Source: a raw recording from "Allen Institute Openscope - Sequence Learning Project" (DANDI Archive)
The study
Head-fixed mice on a running wheel passively watch three 2 s greyscale natural movie clips (A, B, C) while two-photon microscopy images four visual cortical areas at two depths each. Random-order sessions come before and after training sessions, in which A-B-C repeats for 50 min, followed by 20 min of random order. It asks whether cortical neurons come to predict a learned sequence, and whether this is common to several areas.

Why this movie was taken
It is one recording of many, not chosen for what it shows, and may be uneventful. It is an excerpt of a training session (repeats 162-172 of 500, 16 min in; two earlier training sessions). Awake male mouse, 132 days, Cux2-CreERT2;Camk2a-tTA;Ai93: GCaMP6f in upper-layer excitatory neurons brightens when a cell fires. Anteromedial visual cortex (AM), 161 µm deep. Left: fluorescence. Right: same field as dF/F over each pixel's clip median, 0 to +33%; activity lasting most of the clip is therefore hidden. Flickering speckle is noise. 142 frames, 0-59.33 s, about 0.42 s each (4 raw frames averaged); 1.2 µm pixels; motion-corrected. Clips run back to back: A from 0.8 s, B 2.8, C 4.8, repeating every 6 s. Running speed is 0 except about 3-6 cm/s at 51-57 s.

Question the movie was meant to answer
Which cells, if any, change in brightness, when, and is there any relation to clip, sequence position or running?

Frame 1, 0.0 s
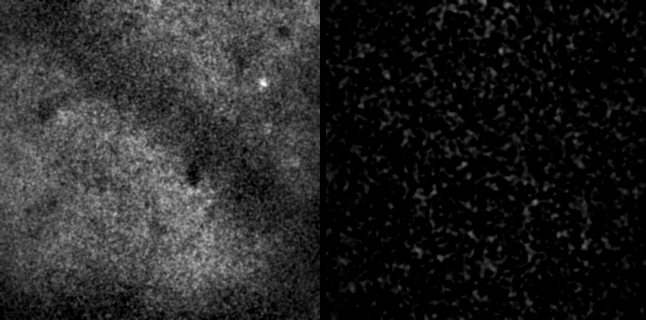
This is layer 2/3 of anteromedial visual cortex, where excitatory neurons combine input from other visual areas with local recurrent and feedback signals. When one of these neurons fires, calcium enters through voltage-gated channels and binds GCaMP6f. The soma then brightens within roughly a hundred milliseconds and fades over several hundred more, so each 0.42 s frame blurs together any spikes within it. If the repeated A-B-C order has been learned, some cells might fire at a fixed clip or in anticipation of one. Running could also change their gain through arousal pathways.

At this moment the mouse is stationary and the last part of clip C is playing, just before A. Most of the labelled tissue is a diffuse glow, probably neuropil (dendrites and axons) plus dim, resting somata that barely stand out. One compact bright spot, probably a soma or a strongly labelled process, stands out, but it has no matching dF/F signal, so its brightness is near its own median and does not show a burst of firing. The broad dark diagonal band is probably the shadow of an overlying blood vessel, which would hide activity beneath it. Elsewhere dF/F shows only noise-like speckle, with no cell convincingly active, though sparse or weak firing could go undetected.

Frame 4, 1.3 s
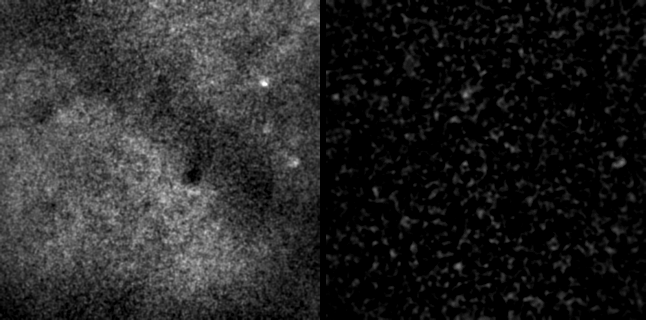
One small neuron or process on the far side of the vessel shadow, beyond the previously noted bright spot, may have fired weakly as clip A began. It was barely visible during the end of C, then stands out at 0.8 s and more clearly at 1.3 s, when a compact dF/F patch appears at the same place. A rise held over two frames would fit a few spikes loading GCaMP6f with calcium, perhaps driven by A's onset or by the C-to-A change. The dark round profile at the edge of the shadow, probably a vessel in cross-section, keeps its size and contrast within noise, so a depth shift is not needed to explain the change, though so small a rise could itself be noise. One occurrence cannot establish clip tuning or anticipation.

The faint dF/F rise across the whole field at 0.8 s is gone by 1.3 s and includes the shadow, so it is not convincing evidence of a population response. The steady bright spot still shows no dF/F burst. The mouse is stationary, so running does not explain the change.

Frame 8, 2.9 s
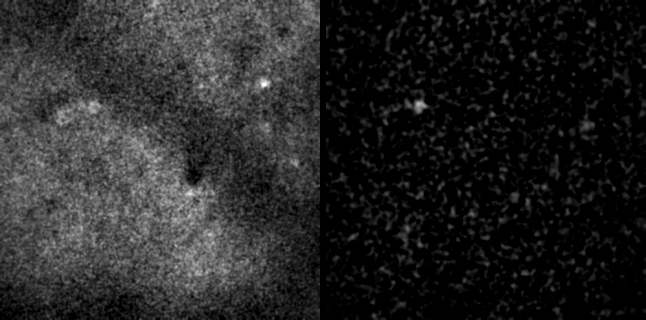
Several neurons fire one after another during clip A, rather than together. The small cell across the vessel shadow peaks at 1.7 s, about 0.9 s into A, and is nearly back to baseline by 2.1 s. This compact rise and fall makes weak firing at 1.3 s more believable than it first seemed.

At 2.1 s three other cells brighten: one at the near edge of the shadow, one beyond it and one deeper in the near-side tissue. The latter two last a single frame, fitting a brief burst or a few spikes. The shadow-edge neuron continues to a much stronger peak at 2.5 s, probably from further spikes, then fades by 2.9 s, just after B begins, as calcium is cleared and GCaMP6f releases it.

These cells may respond to different features of A, and late-A firing could also anticipate B; one pass cannot separate these from spontaneous activity. Two ring-like profiles at 2.9 s look like somata with dim nuclei, though a small focus shift may help reveal them. The mouse remains stationary, so running is not needed.

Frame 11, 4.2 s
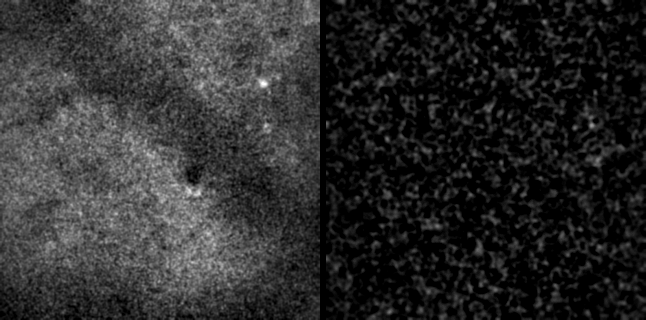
The shadow-edge neuron falls silent early in clip B, and little convincing firing replaces it. Its compact dF/F signal, still present at 2.9 s, is gone by 3.4 s, about 0.9 s after its peak. That fits GCaMP6f releasing calcium as pumps and buffers clear it after a burst. The two ring-like profiles fade too, and the brighter one coincided with this dF/F patch, so calcium loading explains it better than the focus shift I suggested.

One small cell or process just across the shadow brightens at 3.4 s, about 0.6 s into B, and has lost more than half of that rise by 3.8 s. This fits a few spikes. The dark vessel profile keeps its size once the field-wide rise in the same frame is discounted, so a depth shift is not needed. That field-wide rise is nearly as large in the shadow as in labelled tissue, so it is probably added light, perhaps from the stimulus monitor, rather than population firing.

By 4.2 s only a faint spot near the steady bright one rises, too weakly to call firing. The mouse is stationary; repeats must show whether any of these cells prefer A or B.

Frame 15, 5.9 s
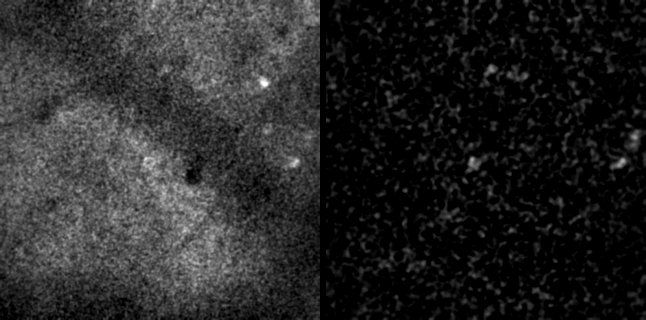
The small far-side cell that fired in mid A (1.7 s) now fires again around the change from B to C. It begins to stand out at 4.6 s, peaks as a compact dF/F spot at 5.0 s and largely fades by 5.5 s, which fits a short burst loading GCaMP6f. The faint rise at 4.6 s could hint at anticipation of C, but that averaged frame may include C's onset at 4.8 s, and late-B drive or spontaneous spiking fits equally well. Having fired in A too, the cell shows no clear preference for one clip.

At 5.9 s, about 1.1 s into C, this cell brightens again. A ring-like soma on the near edge of the shadow and several fainter patches beyond it rise in the same frame. They could share an input from C, but the bright rim beside the dark vessel profile dims at that moment, so a small depth shift may contribute. The second rise is also more elongated than the first, making renewed firing less certain. The mouse is still stationary.

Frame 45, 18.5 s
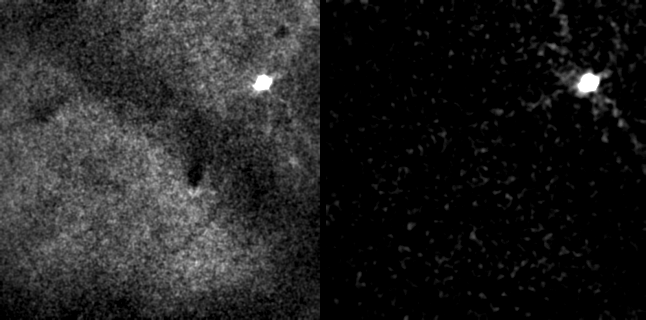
The bright neuron across the vessel shadow fires a strong burst late in C. Near its baseline at 17.7 s, it exceeds the +33% dF/F display limit by 18.1 s, 1.3 s into C, and stays there at 18.5 s. Thin branching processes around it light up too, most clearly at 18.1 s, probably its own dendrites, loaded with calcium by back-propagating spikes or dendritic calcium spikes. The spot is therefore very likely a soma, and motion is unlikely because surrounding tissue hardly changes. The burst could suggest anticipation of A, due at 18.8 s, but late-C drive or spontaneous firing fits as well, and the cell showed no such burst at the three earlier C-to-A changes.

Meanwhile other cells begin to repeat. The ring-like near-edge soma keeps firing to the end of C (6.7 s). The shadow-edge neuron fires late in A at 8.4 s and more weakly at 14.3 s, making three As in a row, and the deeper near-side cell that fired alongside it at 2.1 s joins at 8.0 s. This favours clip locking. In the B from 8.8 s several cells fire together: a near-side cell and the small far-side cell from 9.7 s, a cell touching the bright neuron at 10.1 s, and a second near-side cell as B ends (10.5 s). The next B brings almost none of this, so responses are unreliable. The small far-side cell brightens again at 16.8 s as C begins; having fired in all three clips, it is not selective. The mouse remains stationary.

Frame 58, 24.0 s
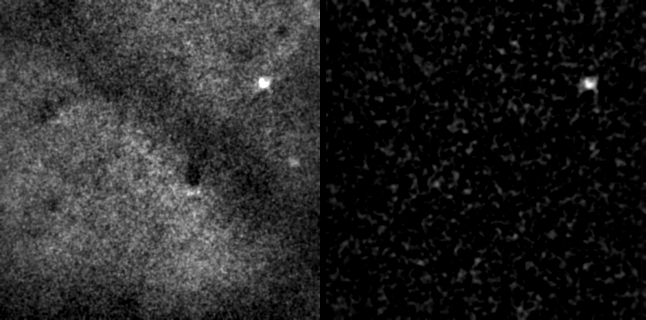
The bright neuron clears its calcium load slowly after the burst, while other cells fire briefly at different points in the sequence. Its fine processes fall below noise by 19.4 s while the soma still exceeds the display limit. Thin dendrites have more membrane per volume and usually clear calcium faster, though their signal was also weaker. The soma fades through 20.2 and 21.0 s, stays modestly above its pre-burst level until 22.7 s and reaches it by 23.1 s, about five seconds after onset. That is slow for GCaMP6f after a few spikes, so the calcium load was large or some firing continued through A and B.

The small shadow-edge neuron fires at 20.2 s, 1.4 s into A. It has now fired late in all four As, which makes clip locking much more likely than chance. At 22.7 s, as B ends, the near-side cell that fired at the end of B at 10.5 s fires again. The small far-side cell fires with it and is still bright at 23.1 s; it had also brightened at 18.9 s as A began, so its firing is not specific to the B-to-C change.

At 24.0 s the bright neuron rises again, more weakly, 1.2 s into C. Late-C drive is possible, but two unequal events cannot show anticipation of A. The mouse is stationary throughout.

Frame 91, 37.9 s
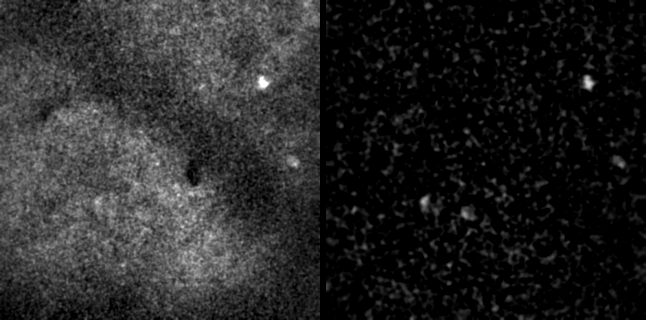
Several neurons now fire repeatedly at the same points in the clips, which suggests that clip content drives them. The shadow-edge neuron fires late in A at 26.5 and 32.4 s, as in every completed A so far. Two deeper near-side cells also favour A: they brighten together just over 1 s into it at 26.1 and 37.9 s, and more weakly at 32.0 s. Mid-to-late B recruits another group. At 28.2 s a near-side cell, a cell just across the shadow and the cell beside the bright neuron fire together, and the end-of-B near-side cell follows at 28.6 s. That last cell fires again at 34.5 s, while the others are weak or silent, so each cell keeps its timing but often fails. The small far-side cell fires in A and at the end of B, without a clip preference. At 35.3 s a different far-side cell fires early in C.

The bright neuron fires again around the change from C to A. It is at baseline 1.0 s into C (35.8 s), has begun firing by 36.2 s, exceeds the display limit at 36.6 and 37.0 s, and is fading by 37.9 s. Its three clear events (18.1, 24.0 and 36.2 s) began late in C, but it was silent in the C from 28.8 s and rose weakly in mid B at 34.1 s. Its tie to late C is therefore uncertain, and late-C drive explains it as well as anticipation of A. The mouse is stationary.

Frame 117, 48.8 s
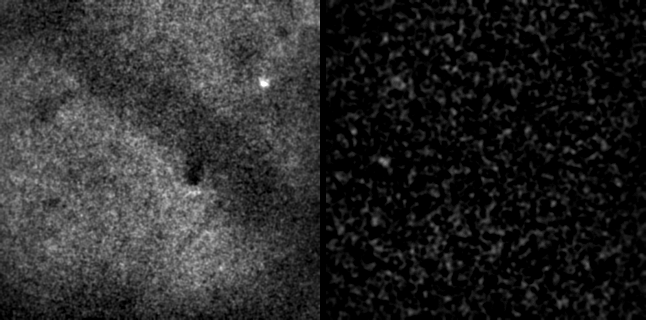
In mid-to-late B the same group of neurons fires together in both Bs here. The neuron immediately beside the bright one fires at 40.0-40.4 s and exceeds the display limit at 45.9-46.3 s. The small cell just across the shadow joins both times, and a near-side cell joins weakly at 40.0 s and more strongly at 46.3 s. The end-of-B near-side cell follows at 46.7 s but fails in the earlier B. These cells also fired at 28.2-28.6 s, at about the same delays, so their activity is locked to B rather than merely clustered. In a random-order session of this field two weeks earlier, before training, cells at the same positions fire at similar delays in B whether A, B, C or grey came before. Drive by B's content is therefore the simplest explanation.

The small far-side soma builds through late B and peaks just after C begins (47.1 s), probably because continued spiking adds calcium faster than it is cleared. The far-side cell that fired early in C at 35.3 s fires again at 47.1 s, and another fires late in C at 42.1 s. The shadow-edge neuron, reliable until now, gives only a weak rise late in A near 38.7 s and almost nothing in the next A, so even the best-locked cell sometimes fails. The bright neuron fades slowly from its burst with small rises at 40.4 and 41.7 s, and shows no burst near either C-to-A change (42.9 and 48.8 s). The mouse is still stationary.

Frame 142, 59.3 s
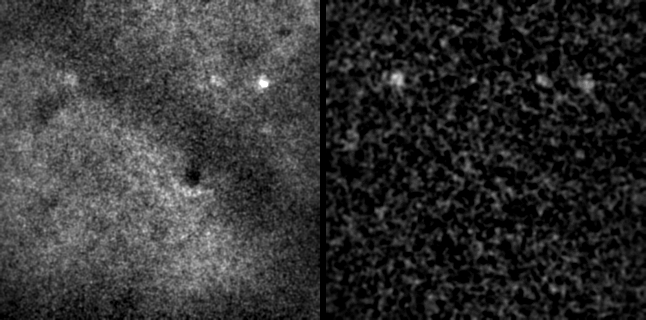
The clip-locked cells fire in their usual order, several more strongly than before, as the mouse begins to run at about 51 s. The shadow-edge neuron leads with its largest late-A response at 50.5 s, still at rest, together with a moderate rise in the bright neuron. The B group follows at 51.8-52.6 s, the end-of-B near-side cell at 52.6 s, the early-C far-side cell at 53.0-53.4 s, which exceeds the display limit, and the late-C far-side cell at 53.9 s. Cells hardly seen before join late in C and early in A, including a near-side cell at 54.3 s, and the ring-like near-edge soma fires at 54.7-55.1 s. Arousal may have raised gain or reliability; in other recordings running lowers average activity in AM but makes visual cortical responses more reliable (PMC8967903). One bout cannot establish this, and firing nearly stops by 56.4 s while the mouse still runs. The whole-field dF/F drop then recurs late in every A and includes the vessel shadow, so it is probably stray monitor light rather than a neural change.

The bright neuron bursts from 56.8 s, as B begins and running ends, and its calcium falls over about two seconds before a small further rise at 58.9 s. This weakens its tie to late C and any anticipation of A. The end-of-B near-side cell fires weakly at 58.5 s and the early-C far-side cell again at 59.3 s, keeping their clip timing at rest.

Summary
Excitatory neurons in layer 2/3 of AM fired in brief bursts, and many kept a fixed time within a clip. Spikes admit calcium and brighten GCaMP6f, and the signal then fades as calcium is cleared. A neuron at the edge of the vessel shadow fired late in A in seven of ten repeats (2.5, 8.4, 14.3, 20.2, 26.5, 32.4 and 50.5 s). A group fired 1-2 s into B in about half or more of the repeats: a near-side cell (six of ten), the cell beside the bright neuron (six), and a second near-side cell as B ended (seven). Two far-side cells fired early and late in C, in about four repeats each, and two deeper near-side cells favoured A. Activity thus passed from cell to cell along the sequence, with frequent failures. The bright neuron beyond the shadow behaved differently. It was quiet for 18 s, burst from 18.1 s with calcium filling its probable dendrites, fired again at 24.0 s (weaker), 36.2 s, 50.5 s (moderate) and 56.8 s, and recovered slowly. The cycle in which the mouse started running (from 51 s) held the strongest responses of several cells.

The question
This movie answers largely. Individual cells clearly change, and about fifteen sites repeat at the same phase of the 6 s sequence, against fewer than one expected when repeats are shifted at random. The bright neuron is not reliably locked: three events began late in C, but others began in late A and at B's onset. A small far-side cell fired in all three clips. A fixed order cannot separate visual drive from prediction, but a random-order session of the same field two weeks earlier, before training, can help. There, cells at matching positions fired at similar delays in B or C in nearly every presentation, whatever preceded. Selectivity for those clips therefore did not need the learned order; whether training altered it remains open. Running may strengthen responses, but one bout is not enough, and activity lasting most of the clip is hidden.

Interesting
1. The cells keep their timing but fail often. In V1, responses to repeated movies are episodes stable in time but variable in gain (PMC8397750), and the matching sites here suggest the same over two weeks. Some failures may be missed weak firing, since in this mouse line only about 40% of single spikes were detected even at high resolution (PMC8060029). Confidence in the clip locking is high, and in the reason for failures low. Test by relating response size to pupil, running and repeat number across all 500 repeats.

2. The B group fired in eight or nine of nine Bs in the earlier random session, when the mouse was mostly running, but in only five to seven of ten here, mostly at rest. Running could raise reliability, as reported across visual areas including AM (PMC8967903), or familiarity could reduce responses. Day and imaging depth also differ, so confidence is low. Compare running and resting repeats within one session, then early and late training at matched speed.

3. The bright neuron took about five seconds to recover after 18.1 s. High GCaMP6f expression may buffer its calcium, or its firing may be prolonged. The slow recovery is clear, its cause is not. Cell-attached recording during imaging would separate spiking from indicator kinetics.

